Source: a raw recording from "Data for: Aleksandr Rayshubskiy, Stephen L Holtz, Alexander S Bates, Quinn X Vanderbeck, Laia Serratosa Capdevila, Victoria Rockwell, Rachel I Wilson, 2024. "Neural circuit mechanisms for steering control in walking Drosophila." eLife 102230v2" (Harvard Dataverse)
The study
The deposit holds 177 volumetric two-photon trials of the central complex in living Drosophila, from four experimental and four control flies. Labels suggest GCaMP6f in E-PG compass neurons (60D05), with pump puffs (presumably ATP) meant to activate P-EN1 neurons through the channel P2X2. Controls carry P2X2 without the P-EN1 driver. All this is inferred, as is tethering on a ball.

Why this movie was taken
It is one control trial of many, not selected for its content. No puff was logged, so whether or when one was given is unknown. Top: green is channel 1 (inferred GCaMP6f), magenta the red detector (source unknown). Bottom: green dF/F of the same field, black-red-yellow-white for 0 to 2.1, relative to each pixel's 20th percentile. 250 frames, 0.2421 s each, 0 to 60.5 s. Each frame averages 3 volumes of 16 planes (nominal step 6 µm), so depths overlap. Smoothed, enlarged 1.5x, no motion correction: brain movement can also change dF/F. Contrast is fixed within this movie only. The neuropil is not named (possibly the ellipsoid body seen obliquely); orientation and scale are unknown. Walking is not shown.

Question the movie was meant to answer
Where in the field is the green signal high, and does its position or strength change during a control trial?

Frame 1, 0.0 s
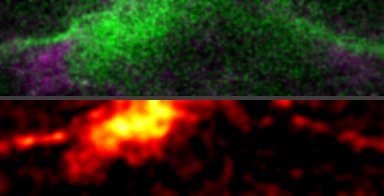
The compass neurons (E-PG, inferred from the driver) are holding a localized bump of activity in one flank of the neuropil. GCaMP6f brightens as spikes let calcium in, and here it peaks in one broad patch, with dF/F near the top of its scale, while most of the opposite flank stays near baseline. These cells therefore differ in activity, rather than simply in how much indicator they carry.

In other work, E-PG dendrites tile the ellipsoid body. Local recurrent excitation and broad inhibition favour a single bump, whose position tracks heading. E-PG cells excite P-EN neurons in the protocerebral bridge, and P-EN neurons, biased by turning signals, project back with an offset and push the bump around. ATP would normally drive P-EN1 cells expressing P2X2. This control lacks that driver, so the trial asks what the bump does without this push; any movement should reflect the fly's own turning, drift or off-target puff effects.

Thin processes run outward from both flanks, probably neurite tracts. The one beside the bump has the stronger dF/F, consistent with activity in the same cells, though brain movement could also brighten a thin edge. Heading cannot be read from this view, and one frame cannot show whether the bump is stable.

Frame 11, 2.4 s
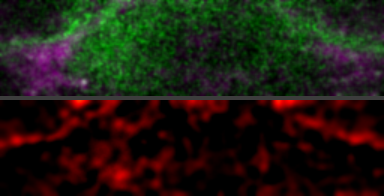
The compass neurons lose their bump over this interval, and no comparable bump appears on the opposite flank. Activity stays strong for about 0.7 s, with its peak concentrating toward the nearby cut edge of the field. It then weakens across the patch, and by 1.9 s dF/F in that flank is close to baseline, where it remains. Landmarks jitter slightly, but far too little to produce so large a fall across a broad flank, so brain movement is an unlikely cause.

The fall takes about a second, slow enough for GCaMP6f to follow a real drop in calcium. Recurrent drive may have weakened, probably because the fly slowed: in other work, the E-PG bump was stronger when flies walked more actively [PMC5440168]. Alternatively, the bump may have moved to cells outside the field, as the early shift toward the edge allows, although other trials of this fly, framed differently, show that this edge hides only the outer part of the arch. Without walking or puff records, neither can be confirmed.

Both outward processes dim with the bump, the nearer one to less than half and the opposite one to baseline, which supports their link to bump activity. The faint thin lines that remain are also where slight brain displacement has most effect. Residual GCaMP6f fluorescence in the flank probably reflects baseline indicator.

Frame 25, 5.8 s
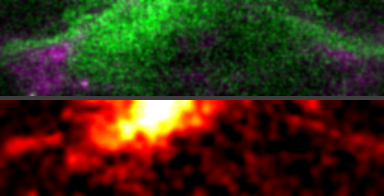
The compass neurons rebuild a bump in the flank that held the earlier one, then shift it and sharply strengthen it. From 2.9 to 4.6 s that flank carries weak, broad GCaMP6f activity. By 5.3 s this has given way to a band nearer the midline, on the side where the outward processes leave, while the flank's deeper part falls quiet. Only then does activity surge, saturating dF/F by 5.8 s at the cut edge, so the true peak may lie outside the field.

The opposite flank stays low, as expected if broad inhibition permits one bump. The weak return in the same flank suggests activity had faded rather than reset, though re-entry from outside the field remains possible.

Losing one sector while gaining its neighbour fits a moving bump. The fly probably began walking and turning, engaging its own P-EN neurons, but an off-target puff effect cannot be excluded. Landmarks shift too little for brain movement to explain so large a local rise.

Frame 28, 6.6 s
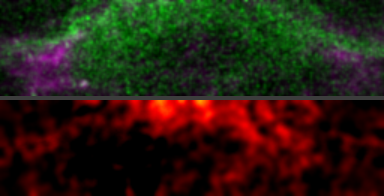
The compass neurons cannot hold the surge: activity falls while its centre shifts across the midline. The bump is already well below saturation by 6.1 s, though still spread through its flank. By 6.3 s its deeper part has quieted, leaving a peak at the cut edge. By 6.6 s that flank is mostly at baseline, with only weak GCaMP6f activity near the midline and extending into the opposite flank, which had been low.

Loss on one side with gain on the other suggests a moving bump, probably pushed by the fly's own P-EN neurons during a turn. The gain is much smaller than the loss, so recurrent drive may have weakened and left activity broad and poorly focused. Part of the peak may also lie beyond the cut edge, although other trials of this fly, framed differently, show that this edge hides only the outer part of the arch. The opposite flank also gives lower dF/F in those trials, so uneven sampling could contribute. Some of the old flank's fading signal may be GCaMP6f decay lagging behind spiking. The landmarks stay nearly in place, so brain movement is unlikely to explain the main drop, though it could affect the weakest edges.

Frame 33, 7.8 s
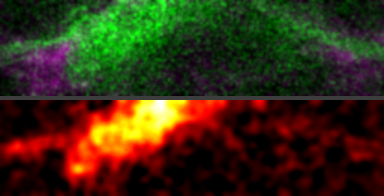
The compass neurons carry activity a little further into the opposite flank, gather it into a strong bump at the midline, then send it back into the flank it had just left. At 6.8 s GCaMP6f activity in the opposite flank's upper part is stronger than at 6.6 s, forming one end of a band that is highest at the midline. Two patches at the cut edge near the midline then strengthen, and by 7.3 s they form one saturated bump while the opposite flank dims. This sharpening fits recurrent excitation and broad inhibition letting one site win, though part of the peak may lie just outside the field.

The bump barely moves until 7.5 s, then within a frame or so spreads down the original flank as its peak falls. Its elongated shape may be a fast-moving bump smeared by volume averaging and slow GCaMP6f decay. The reversal suggests the fly changed turning direction, shifting the balance of P-EN input, but drift is possible.

The outward process beside this flank brightens from 7.5 s, just before the flank fills, as expected if it carries activity from these sectors. Steady landmarks argue against brain movement.

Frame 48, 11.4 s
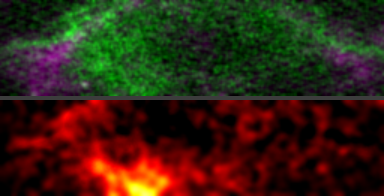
The compass neurons carry their bump down the flank, back, then to its far end, with activity travelling along an arc in both directions. By 8.3 s the midline end has quieted and the bump fills the flank. It weakens there through 9.0 to 9.7 s, then by 10.2 s returns to the midline cut edge, saturating over a larger area at 10.7 s. At 10.9 s activity fills the whole flank, at 11.2 s it is centred in the deeper half, and by 11.4 s the midline end is near baseline while GCaMP6f peaks at the opposite, deep cut edge. Part of the bump may therefore lie outside the field.

Each intervening sector becomes active in turn, so the last shift is a sweep along the whole flank in about 0.7 s rather than a jump. Two reversals suggest changing turns acting through the fly's own P-EN neurons, with strength probably following walking vigour. Landmarks hold still, so brain movement does not explain the new deep peak.

Both outward processes are active at 10.7 s, although the opposite flank stays low. In other work, E-PG cells from neighbouring wedges project to opposite sides of the bridge, so one bump could engage both tracts.

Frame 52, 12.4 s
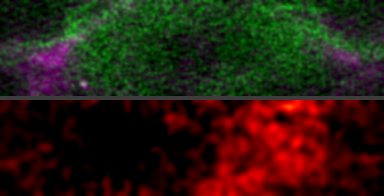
The compass neurons hand their activity to the opposite flank, which now holds the peak for the first time in this trial; around 7 s it carried only the shoulder of a midline bump. At 11.7 s GCaMP6f still peaks at the deep cut edge of the original flank, though over a narrower area, while the deep sectors between the flanks are moderately active and the opposite flank begins to rise. By 11.9 s the old peak has collapsed and the new flank is moderately active, from its deep end upward. At 12.4 s activity there is broad and well below saturation, and the original flank is at baseline.

Following the sweep from the midline end to the deep end, with the intervening deep sectors active on the way, this fits a bump continuing around a ring, probably driven by P-EN input during a turn. Together with the earlier partial crossing at the midline end, it supports an ellipsoid body view. A jump, with inhibition silencing the old site, is less likely. The low, wide profile may reflect weaker recurrent drive, fast-motion smearing or a peak outside the field. It may also reflect uneven sampling, since this flank gives lower dF/F in other trials of the same fly.

Nearly stable landmarks argue against brain movement causing the exchange.

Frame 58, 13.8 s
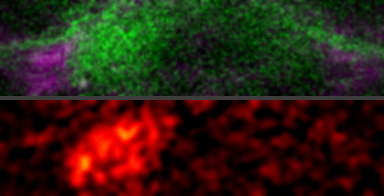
The compass neurons return their activity to the original flank, re-entering from its deep end. The opposite flank holds its broad activity through 12.6 s, stretching from the midline end to the deep edge, then falls by about half by 12.9 s. Both flanks are weak only briefly: at 13.1 s GCaMP6f is already rising at the original flank's deep end. That patch builds through 13.4 s, eases slightly, then by 13.8 s strengthens and spreads up the flank toward the midline end.

This retraces the last crossing, so the bump has probably reversed around the ring as turning changed P-EN input. The dip between the flanks lasts only about a quarter of a second, which a fast bump smeared by slow GCaMP6f decay, or one passing just beyond the deep cut edge, could explain without any loss of drive. The late surge probably reflects stronger recurrent drive or a peak re-entering the field.

The nearby process stays only modestly active, so its engagement may depend on which part of the flank holds the bump. A nearly fixed bright landmark argues against brain movement.

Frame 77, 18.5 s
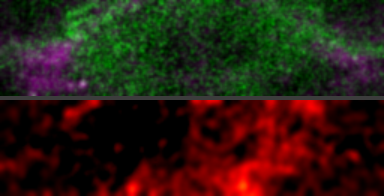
The compass neurons strengthen their bump in mid-flank, move it to the deep end of the original flank, hold it there, then pass activity to the opposite flank for the second clear time. At 14.1 s GCaMP6f peaks in mid-flank; by 14.6 s it has turned back toward the deep cut edge while still filling much of the flank. By 16.0 s the rest has quieted, and a compact bump stays at that edge through 17.9 s. At 18.2 s it weakens as activity spreads along the deep sectors toward the other side, and by 18.5 s only a small remnant is left while the opposite flank is broadly and moderately active, strongest at its deep end.

Holding and then crossing at the deep end again supports a ring. The fly probably kept a steady heading for about two seconds, then turned, its P-EN neurons driving the shift; activity in the intervening sectors makes a jump less likely. The wide, weaker profile could be a moving or poorly focused bump, or one peaking outside the field.

The original flank's outer margin stays modestly bright from about 16.0 s until the handover, apart from the bump. Landmarks are steady here, so sideways brain movement is unlikely; it may be a neurite at the margin or a small shift in depth.

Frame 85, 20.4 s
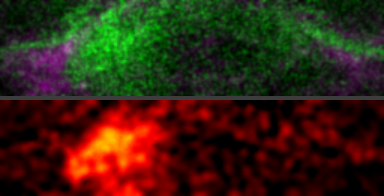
The compass neurons carry their bump back across the deep end into the original flank, this time as an almost continuous sweep. The opposite flank first strengthens, at 18.7 s, so the wide profile at 18.5 s was probably a bump still building. GCaMP6f activity then retreats to that flank's deep end by 19.2 s, bridges the deep cut edge at 19.4 s, and sits mainly on the original side by 19.7 s. By 20.2 s it is climbing the flank, and at 20.4 s it forms a strong, broad bump mid-flank while the deep edge weakens.

Activity in the intervening sectors favours a bump moving around a ring over a jump for this crossing. The fly's own P-EN neurons probably drove it during a reversed turn, with recurrent excitation strengthening it on arrival, though slow calcium decay may widen the bridge.

A thin patch at the opposite flank's outer margin lingers to 19.4 s, separate from the sweep. It could be brain movement or tract activity.

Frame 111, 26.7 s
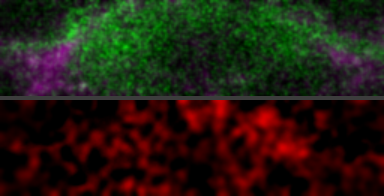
The compass neurons move their bump to the midline end, let it fade, briefly rebuild it at full strength in the original flank, then sink into weak, spread-out activity. The bump is strong at the midline cut edge by 20.9 s, weakens from 21.4 s, and by 22.6 s only faint GCaMP6f activity remains. A weak patch grows in the deeper original flank from 23.3 s and gathers at the deep end by 24.3 s. By 24.8 to 25.0 s it has become a strong mid-flank bump, which drops to moderate, broad activity through 25.8 s. By 26.7 s that flank is near baseline, with weak activity from the midline end into the opposite flank's upper part.

Regrowth within half a second, from the deep end up the flank, suggests recurrent drive returned to a faded bump and P-EN input moved it, probably as the fly became active. It then ran down again, so the drive was brief. The final pattern resembles the midline-end crossing at 6.6 s, but is too weak to tell a moving bump from diffuse activity.

The brain makes a marked movement from 23.6 to 24.1 s, when both outward processes appear as thin lines beside dark margins, so those lines are mainly movement. Landmarks are back in place before the strong bump forms, so movement does not explain it, though the fly may have moved its body just beforehand.

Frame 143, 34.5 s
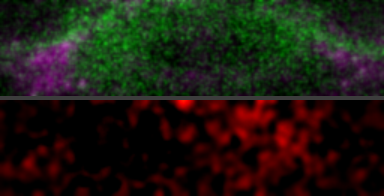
The compass neurons stay in a low-activity state for most of this interval, broken by one brief, moderate bump that appears to travel around the ring. At 27.9 s a modest GCaMP6f patch lies at the original flank's deep end, but from about 29 to 30.6 s only faint activity remains, mostly opposite. At 31.1 to 31.3 s activity appears near the midline and along the opposite flank's upper part. It shifts deeper in that flank by 31.6 to 31.8 s and weakens, and at 32.8 to 33.0 s a patch peaks at the original flank's deep end. Faint activity is back in the opposite flank by 33.8 s and lies toward the midline end by 34.5 s.

Sectors peaking in this order favour a moving bump over separate sites, passing from the midline end around past the deep end in about 1.5 s, probably under P-EN input. Activity on both sides at 33.3 s is then probably the bump turning back, blurred by calcium decay, although two weakly competing sites remain possible.

Weak recurrent drive, probably in a resting or slow fly, would explain the low activity; a peak beyond the deep cut edge could too. The opposite flank gives lower dF/F in other control trials of this fly, so its weakness may partly be uneven sampling. Landmarks shift too little to create the moderate bump.

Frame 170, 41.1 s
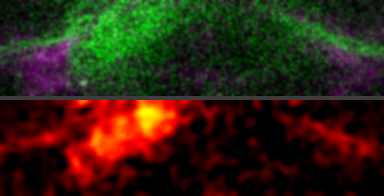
The compass neurons carry weak activity across the midline and back, then rebuild it in the original flank in two steps, ending with a much stronger bump. From 35.2 s the opposite flank's upper part strengthens, and at 36.0 to 36.2 s GCaMP6f activity spans the midline into the original flank's upper end. It then withdraws to the opposite flank's deep end by 36.9 s and is diffuse at 37.2 s. The original flank is moderately active by 37.7 s; activity sinks to its deep end at 38.4 s, climbs to the midline end by 39.1 s and fades almost to baseline at 40.3 s. A patch at the midline end at 40.6 s grows within half a second into a bump that is strong along the flank at 41.1 s, while the opposite flank is near baseline.

The withdrawal from the midline fits a bump turned back by changing P-EN input. The diffuse moment at 37.2 s leaves open whether it then swept past the deep end or re-formed in the original flank. Near-silence between the two steps suggests recurrent drive failed and returned, probably as the fly became more active. The bump re-formed near where it had faded.

Both outward processes brighten at 41.1 s despite the quiet opposite flank, again consistent with one bump engaging both tracts. Landmarks are steady, so brain movement explains neither this nor the surge.

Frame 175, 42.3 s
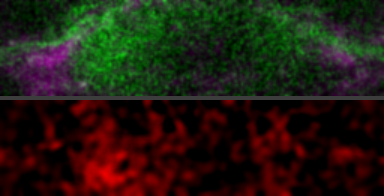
The compass neurons lose the strong bump within about 0.7 s, leaving weak activity that settles toward the original flank's deep end. At 41.3 s GCaMP6f stays high at the midline cut edge while the lower flank dims, so the bump first narrows or moves outward. That edge fades by 41.5 s, and by 41.8 s only weak, broad activity fills the flank. A modest patch appears at the deep cut edge at 42.0 s and weakens by 42.3 s.

The deep area was near baseline at 41.1 s, so its rise is not simply leftover calcium. Recurrent drive probably dropped, perhaps as the fly slowed, leaving a poorly focused bump that drifted down the flank. A peak leaving past the midline edge is less likely, because other trials of this fly, framed differently, show that this edge hides only the outer part of the arch.

Both outward processes dim with the bump, supporting a shared source, though slight brain movement may contribute. The opposite flank shows only faint activity, so no clear handover has occurred.

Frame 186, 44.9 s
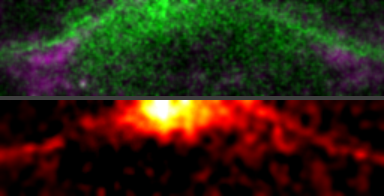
The compass neurons rebuild their bump in the original flank and move it twice toward the midline end, with a retreat between. By 42.8 s the weak deep patch has become moderate GCaMP6f activity along the whole flank, and at 43.2 s this gathers into a strong peak near the midline. Activity then spreads back down the flank, reaching its outer, deeper part by 44.0 s. It fades to a weak patch in the upper flank at 44.5 s, and by 44.9 s it saturates at the midline cut edge, with a shoulder into the opposite flank's upper part.

Reversals within about a second suggest a bump jostled by changing P-EN input, probably during small turns. Recurrent drive probably dipped near 44.5 s and then recovered, though a peak entering from outside the field could also explain the surge.

The quick regrowth across the original flank, while the opposite one stays low, makes a faded bump at 42.3 s likelier than one passing around the ring. Landmarks shift too little for brain movement to explain the surge.

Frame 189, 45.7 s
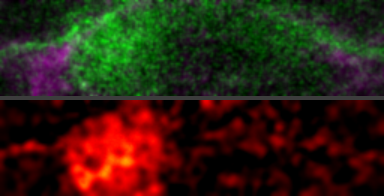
The compass neurons send their bump from the midline end back down the original flank, where it weakens and then regains some strength. By 45.2 s the saturated peak has roughly halved and GCaMP6f activity stretches along the upper flank. At 45.4 s it is weaker and centred mid-flank, and by 45.7 s it forms a broad, moderate patch reaching the deep edge, while the midline end is largely quiet.

Activity in the intervening sectors favours a moving bump over a jump, probably driven by the fly's own P-EN neurons during a reversed turn. The deep sectors were near baseline at 44.9 s, so their rise reflects new calcium. The dip may be a fast-moving bump smeared across sectors, or briefly weaker recurrent drive.

The opposite flank's shoulder has gone and its process dims, while the nearer process stays modestly active. Landmarks are steady through the dip, so it is not a movement effect. A small shift at 45.7 s could alter thin edges, but hardly explains activity that had already been moving down the flank.

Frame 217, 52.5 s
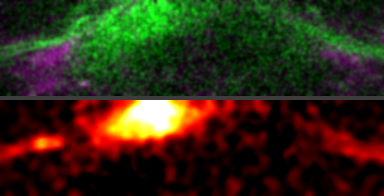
The compass neurons let their bump weaken and rest at the deep end, rebuild it along the same flank, then drive it to the midline end. GCaMP6f activity sinks toward the deep end by 46.9 s and recovers briefly in mid-flank at 47.4 s. From 47.9 to 48.6 s it is held as a modest patch in the deeper flank. It reappears up the flank at 48.8 s, and by 49.1 s the flank is strongly active again. The bump settles slightly deeper at 50.3 s, climbs at 51.3 s, and saturates at the midline cut edge by 52.5 s while the deep sectors go quiet.

The deep patch keeps about half its earlier strength throughout, so a weakened bump persisted rather than vanishing. Both outward processes are dim at 47.9 s and brighten as the bump returns, as expected from weaker drive. They may simply be engaged less by deep sectors, however, and part of the bump may lie beyond the deep cut edge. A pause in walking followed by renewed activity would fit, and the final climb suggests P-EN input during a turn.

The opposite flank stays low, consistent with broad inhibition. Landmarks are steady at 52.5 s, so brain movement does not explain the final shift.

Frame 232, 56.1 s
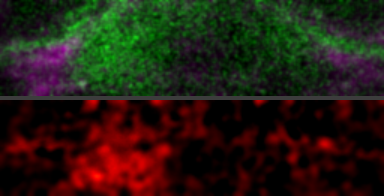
The compass neurons let their strong bump run down, swing it briefly across the midline, then bring it back to end weak and deep in the original flank. From 52.5 to 54.4 s GCaMP6f activity slips from the midline end down the flank while its peak mostly falls, suggesting slow P-EN-driven movement with weakening recurrent drive. Between 54.4 and 54.9 s the flank empties. At 55.2 s activity has strengthened again at the midline end, spanning the midline with a shoulder into the opposite flank. It retreats to the original flank's upper part at 55.4 s, lies along mid-flank at 55.6 to 55.9 s, and by 56.1 s is weak and deep.

The loss in the flank and the gain at the midline come together, so part of the apparent collapse is the weakened bump moving. Its return passes through the intervening sectors in order, and deep sectors near baseline at 55.4 s gain calcium. This favours a faded bump carried out and back, probably by opposite small turns, over a peak leaving the field. The fly may also have slowed.

The opposite process dims by 53.7 to 54.4 s, before the nearer one, so the two do not weight the bump's sectors equally. Small landmark shifts could affect these thin lines, but hardly the main movement.

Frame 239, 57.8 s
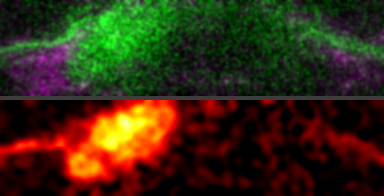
The compass neurons re-ignite their bump from the weak deep patch, then drive it up the original flank. GCaMP6f activity is still faint at 56.4 s, jumps to a moderate level across the mid-to-deep flank by 56.6 s, and nears the top of the scale at 57.3 s, strongest in the outer, deep part. It eases slightly at 57.6 s. By 57.8 s the peak has moved toward the midline end, while the deep edge is mostly quiet and a weaker lobe remains in the outer part.

The rise fills the flank's interior rather than spreading in from a cut edge, so a faded bump regaining recurrent drive is likelier than one returning from outside the field. The fly probably became active again, then turned, its own P-EN neurons moving the bump; walking is not recorded.

The nearer process brightens with the bump, the opposite one only weakly, so their coupling remains uneven. The opposite flank stays low, consistent with broad inhibition. A nearly fixed landmark beside the flank argues against brain movement causing the surge.

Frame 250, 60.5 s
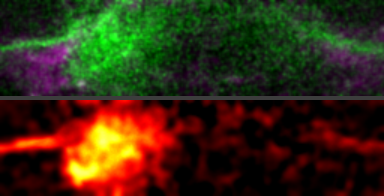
The compass neurons carry their bump up to the midline end, hold it there, then return it to the outer, deeper part of the original flank. The climb at 57.8 s was only partial, since by 58.3 s GCaMP6f activity fills the flank again. By 58.8 s it saturates at the midline cut edge while the deeper sectors quiet. It stays until 59.5 s, and by 60.0 s has shifted back, strengthening there by 60.5 s.

Renewed calcium in the deep sectors supports a moving bump, probably pushed by the fly's own P-EN neurons during opposite turns. The peak remains strong, so recurrent drive probably held while position changed. The nearer process dims with the bump at the midline end and recovers on its return, suggesting a sector-specific link, although its shape also shifts, so brain movement may contribute. A fixed landmark beside the flank argues against movement causing the main shift.

The trial ends with an active bump: its position and strength varied repeatedly in this control, without P-EN1-driven P2X2.

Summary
E-PG compass neurons, inferred from the driver, appear to hold one main activity bump in a ring-like neuropil, seen here partly cut off. In other work, recurrent excitation and broad inhibition sustain the bump, and P-EN neurons move it as the fly turns [PMC5440168]. Here GCaMP6f activity began strong in one flank (0 s), faded by 1.9 s, and saturated again by 5.8 s. It then shifted back and forth between the midline and deep ends, sweeping the whole flank at 10.7–11.4 s. Activity reached the opposite flank around 12 and 18.5 s, and crossed back through the deep end almost continuously at 18.7–20.4 s. It faded, returned strongly but briefly at 24.8–25.0 s, then stayed low from about 26 to 37 s. In that period a moderate bump passed down the opposite flank at 31.1–31.8 s, and another spanned the midline at 36.0–36.2 s. The original flank regained activity by 37.7 s, fell almost silent at 40.3 s, and was strong by 41.1 s. The bump then collapsed, re-formed and moved repeatedly, saturating at the midline end at 44.9, 52.5 and 58.8 s. Turning, walking vigour and visual cues may all have contributed, but none was recorded.

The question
The movie answers partly. High activity lies mostly in the original flank: its middle (0, 24.8, 60.5 s), deep end (11.4, 16.0–17.9 s) or midline end (44.9, 52.5, 58.8–59.5 s). The opposite flank is active less often and more weakly (12.4, 18.7, 31.3, 36.2 s). Position and strength therefore both change during this control trial; 10.7–11.4 and 18.7–20.4 s best show movement, and 41.1–42.3 s a collapse. Other control trials of the same fly also show the bump moving, fading and returning, so this is ordinary behaviour for this animal. Landmarks are steady apart from a small offset until 3.6 s and a marked movement at 23.6–24.1 s, which alter thin processes but hardly the broad bump. Differently framed trials show that the midline edge hides only the outer part of the arch, while how much lies beyond the deep edge is unknown. The baseline is set per pixel, and walking and puffs are unknown, so full ring position, cause and any puff response remain unresolved.

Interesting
1. Bump strength can fall almost to baseline and recover near where it faded (midline end, 39.1–41.1 s), or persist at about half strength at the deep end (47.9–48.6 s). The circuit may retain heading while its drive weakens. Sure of the recovery, unsure of retained heading. Image the whole ellipsoid body with walking and visual cues recorded; in other work a brighter cue narrows the bump and can raise its amplitude [PMC12321575], so cues matter as well as walking.

2. Opposite-flank episodes stay weaker. The same flank is weaker in four other trials of this fly, including one in which it is active much more often, so uneven sampling or circuit gain is likelier than a preferred heading. Fairly sure of the amplitude bias, unsure of its cause. Rotate a visual landmark through the whole ring, with a stable fluorophore to correct for sampling.

3. Both outward processes follow the original flank, even the one leaving beside the opposite flank (correlations about 0.9 and 0.8 after correcting for movement), and neither rises with the opposite flank. The nearer one follows mid-flank most; the other also responds at the midline and deep ends. This fits E-PG cells of neighbouring wedges sending axons to different sides. Moderate confidence, because the processes are unidentified (bridge or gall tracts) and opposite-flank activity was weak. Trace single E-PG cells and image the ellipsoid body, bridge and gall together.

